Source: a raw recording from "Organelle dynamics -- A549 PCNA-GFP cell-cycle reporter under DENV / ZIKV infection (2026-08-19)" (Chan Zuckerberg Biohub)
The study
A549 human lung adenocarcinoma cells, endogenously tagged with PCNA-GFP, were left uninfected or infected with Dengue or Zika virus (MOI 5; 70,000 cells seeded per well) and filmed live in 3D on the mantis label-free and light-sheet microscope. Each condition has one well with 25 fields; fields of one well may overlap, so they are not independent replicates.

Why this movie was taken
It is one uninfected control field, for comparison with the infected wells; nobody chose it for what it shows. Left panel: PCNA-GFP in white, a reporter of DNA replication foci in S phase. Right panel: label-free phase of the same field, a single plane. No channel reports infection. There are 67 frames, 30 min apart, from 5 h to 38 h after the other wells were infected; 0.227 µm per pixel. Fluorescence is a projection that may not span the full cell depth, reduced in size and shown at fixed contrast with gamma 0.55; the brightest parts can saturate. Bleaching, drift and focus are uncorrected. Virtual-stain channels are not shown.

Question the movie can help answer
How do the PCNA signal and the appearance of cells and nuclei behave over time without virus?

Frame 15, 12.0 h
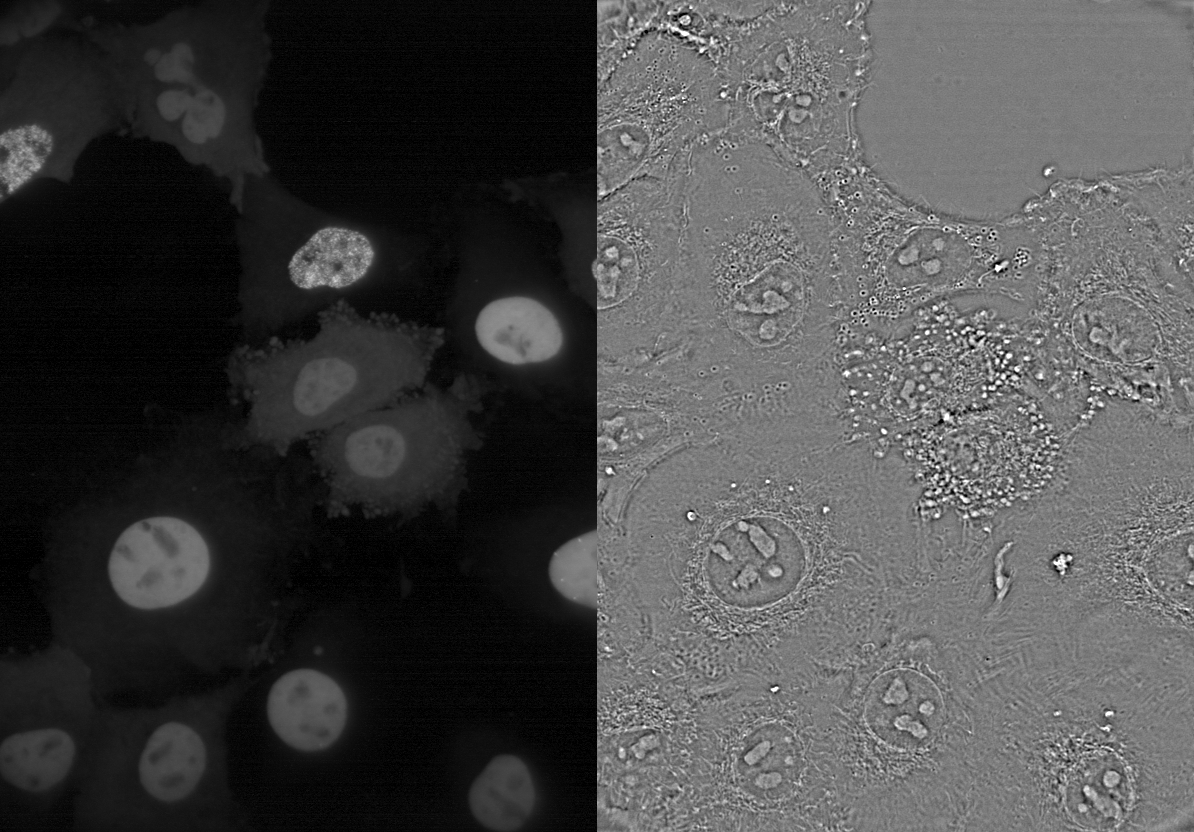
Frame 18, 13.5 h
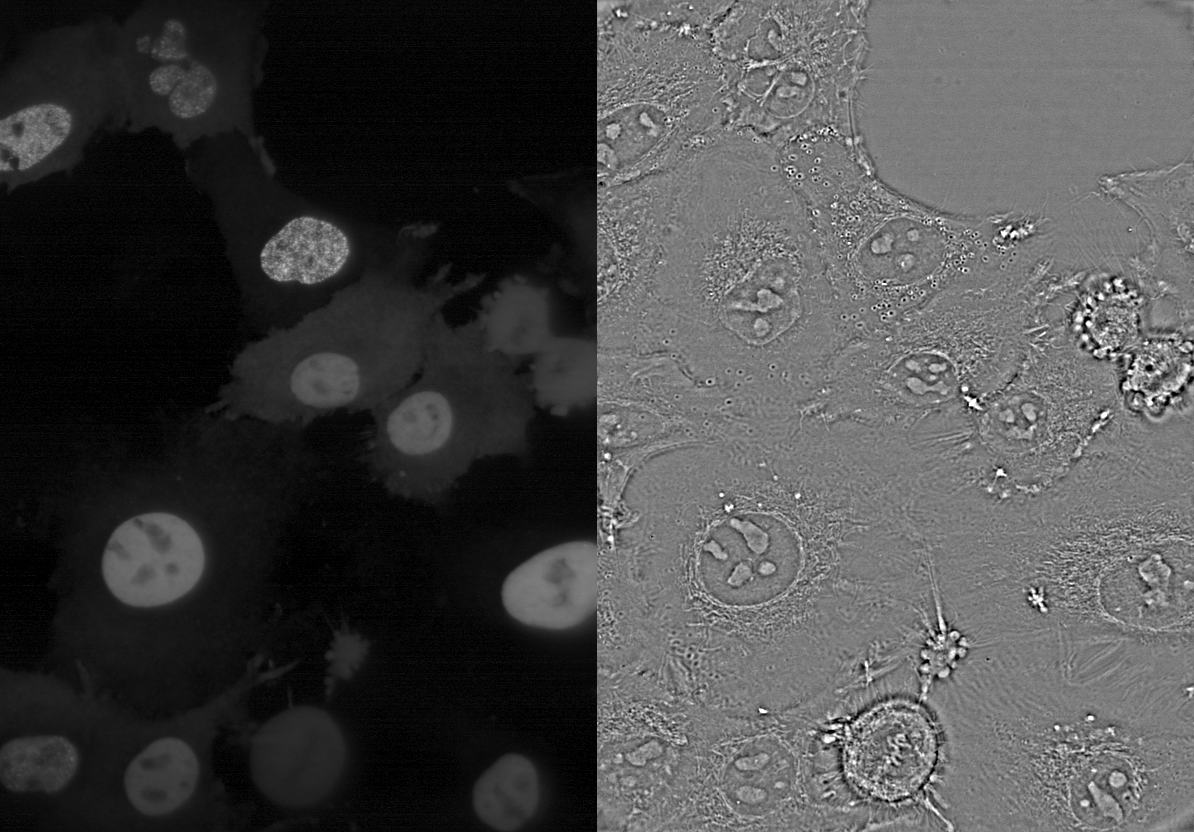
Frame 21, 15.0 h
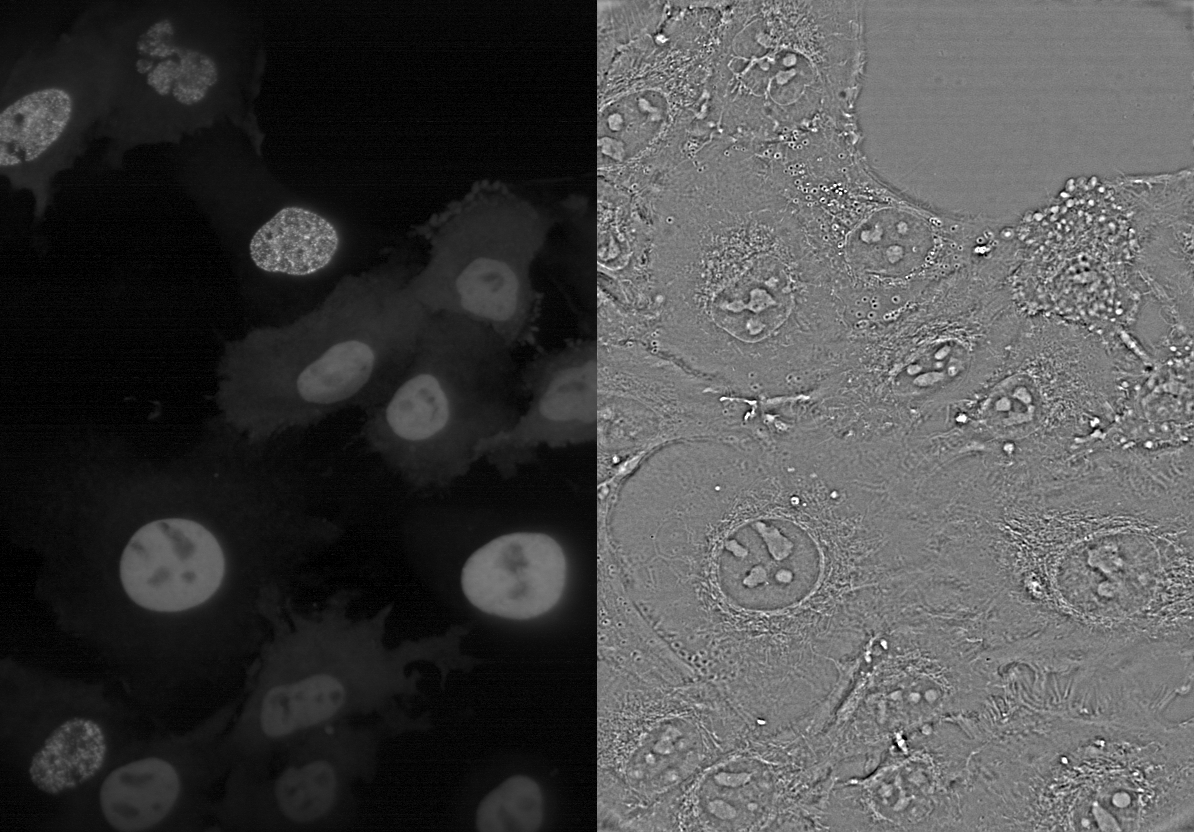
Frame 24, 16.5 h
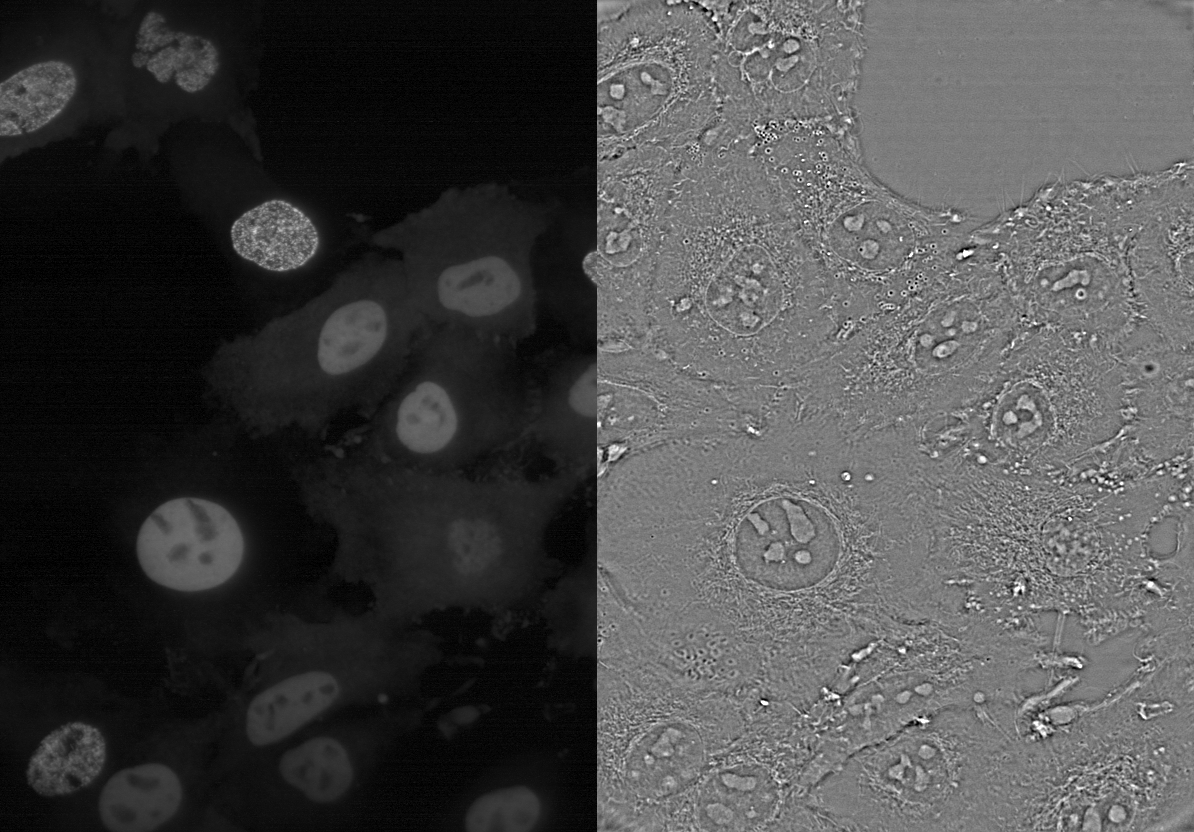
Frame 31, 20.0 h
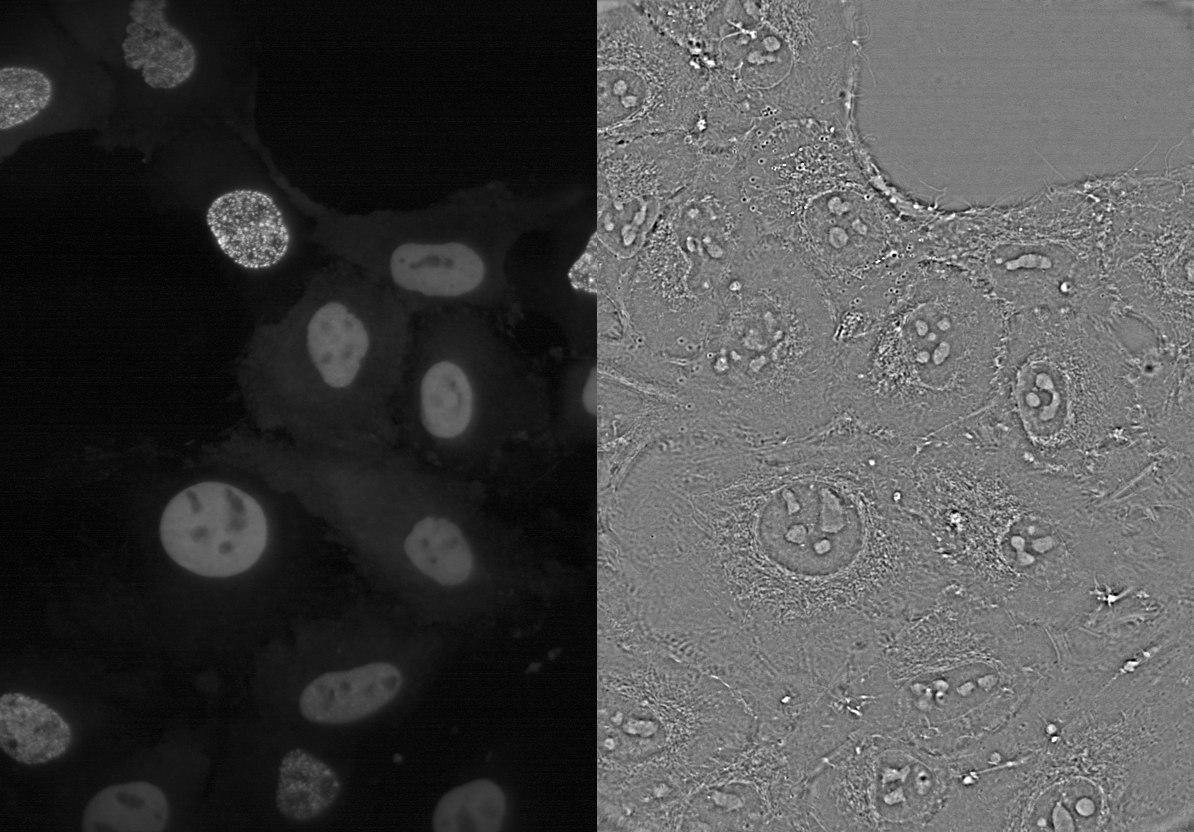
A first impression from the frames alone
Neighbouring sisters with a shared birth split between replication and a focus-free state of at least 27 h. Seen: the two daughters look alike as they re-import PCNA, yet one gains foci at about 20.5 to 21.0 h and finishes S phase by 37.0 h, while its close neighbour sister stays diffuse to the end. The shared field conditions make a purely environmental cause less likely. Inference: unequal p21 or CDK2 activity, or unequal DNA damage inherited or acquired after mitosis. Other sister pairs here stay in step, so splitting is not universal.

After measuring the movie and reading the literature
Twin cells part ways after one division
Two daughter cells born together look alike for about nine hours, then one copies its DNA while the other shows no sign of copying for the 27 hours until filming stops; such a split was seen in 5 of 12 sister pairs scored by hand in five uninfected fields of one well, and the phenomenon is already well known.

What cannot be tested comes first: nothing in this film reports p21, CDK2 activity or DNA damage, so the first reader's mechanism is untested, and filming stops at 38 h, so G0 cannot be told from a long G1. The test that could be run, shuffling fates between pairs, shows no sister-specific effect: 5 split pairs of 12 against 5.2 expected.

What is seen is firm. The central cell divides at 11.0 h and its daughters rebuild similar nuclei; at frame 28 their areas differ by about 8% and mean PCNA by about 10%. At 20.5-21.0 h one acquires replication foci. Its focus index rises from 0.08 to 0.36, peaks at 0.58 at 36.5 h and drops at 37.0 h, an S phase of about 16 h. Its sister stays between 0.078 and 0.099 in all 52 measured frames. Their tracks stay at least 80 px apart with no step over 25 px. The panel edge cuts the quiet nucleus in the last 5-6 h. The projection could hide foci outside its depth, and the raw stack was not available, but 52 consecutive negative frames make that unlikely. There is no averaging over cells, and every frame of the main movie was measured.

Splits recur. In field 0007 two mothers, dividing near frames 13-14 and 23, each give one daughter that starts near frame 39-40 and one diffuse to the end. In field 0135 a mother at frame 12 does the same. In field 0134 a mother at frame 35 gives one entry by frame 60 and one sister still diffuse 16 h after birth, which may only be late. Against this, six pairs both enter: two in the main movie (frames 30/33 and 64/64), two in 0134 (33/34, and one about 6.5 h apart), one in 0007 (31/36) and one in 0004. One 0135 pair shows no foci in either sister to the end. In all 5 of 12 are split, a description of trackable pairs in one well, not a rate; with a 10 h window only 3 of 11 are.

The best explanation is ordinary proliferation-quiescence heterogeneity. The nearest paper opened, Barr 2017, reports one sister arresting and the other cycling in 9 of 64 divisions and ties arrest to p21 and inherited damage. A549 cells are known to enter p21-dependent quiescence after mitosis, about 21% of them, and asynchronous sister decisions have been described in prostate cancer cells and fibroblasts. What remains new is one more example, with no new principle. The dataset record reports none of it.

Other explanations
1) Swapped identity: excluded for the main pair from frame 16, and frames 13-16 show two separate cells; <0.01. 2) Foci missed in the quiet sister (outside the projected depth, out of focus, or off the panel edge late): about 0.03; the index is low in all 52 frames, about 40 of them with the whole nucleus in view, and neighbours show foci in the same frames; the raw stack was not available. 3) Quiet sister is merely slow and would enter after 38 h: open, about 0.4; one 0134 pair enters about 6.5 h apart. 4) Local crowding or contact: about 0.1; sisters are near neighbours, which weakens it but does not exclude it. 5) Unequal chromosome segregation: not readable without a DNA marker. In field 0007 the sister with visible micronuclei replicates and the other is quiet, so visible micronuclei do not explain quiescence in that one pair. 6) Light damage: not testable, about 0.1 as a contribution.

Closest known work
Nearest: PMC5364389 (Barr 2017; opened, selected passages): both daughters followed with p21-GFP; 45/64 both cycle, 10/64 both arrest, 9/64 (14%) one arrests and the other cycles; twin arrest exceeds the 4.4% expected by chance; 53BP1 focus in only one sister in 29% of divisions (41/142). Same: exactly this split. Differs: p21 and damage are measured; arrest definition and imaging differ. Left as new: only one more example in A549. PMC11876327 (p21 in NSCLC, 2024; opened, selected passages): A549 with mRuby-PCNA and a CDK2 reporter; about 21% of A549 cells downregulate CDK2 on leaving mitosis, p21-dependently; G0/G1 cells have the lowest PCNA. Same cell line and state; the passages read do not report sister pairs. PMC8703172 (Pulianmackal 2021; opened, selected passages): asynchronous proliferation-quiescence decisions between sisters in 3T3 and prostate cancer cells; other cell lines and a p27K- reporter. PMC5464964 (not opened, abstract only): endogenous tagged PCNA as cell-cycle and quiescence reporter. PMC10359942 (not opened, abstract only): mother p21 and daughter fate under glucose withdrawal.

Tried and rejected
Against my reading or limiting it: the shuffle test shows no sister-specific effect; with a fixed 10 h window 3 of 11 pairs are split, 2 both and 6 neither, with 12 h 4 of 11, and with 15 h 5 of 10, so the count depends on follow-up (before the 0004 pair was added); in field 0004 the one scored pair is not split; field 0134's split has only 16 h of follow-up; the main quiet nucleus is clipped late. The automatic tracker lost several nuclei in crowded or edge regions (main B_R; other2 f9_L and f12_small in part; other3 f7_L; other5 f13_R). Those numbers were not used, and the pairs were scored by eye, with a local index for other5 f13_R (0.042-0.049 at frames 27-37, 0.114 at 39, 0.228 at 41). A single-frame index of 0.131 in other2 f9_R at frame 18 coincides with a bright streak and was discounted. The main right-edge pair (mitosis frame 17) was not scored because one sister leaves the field. Falling PCNA as evidence of deep quiescence: set aside, bleaching uncorrected. Not possible here: p21, CDK2, 53BP1 or DNA readouts, raw z-stacks, longer filming, independent wells.

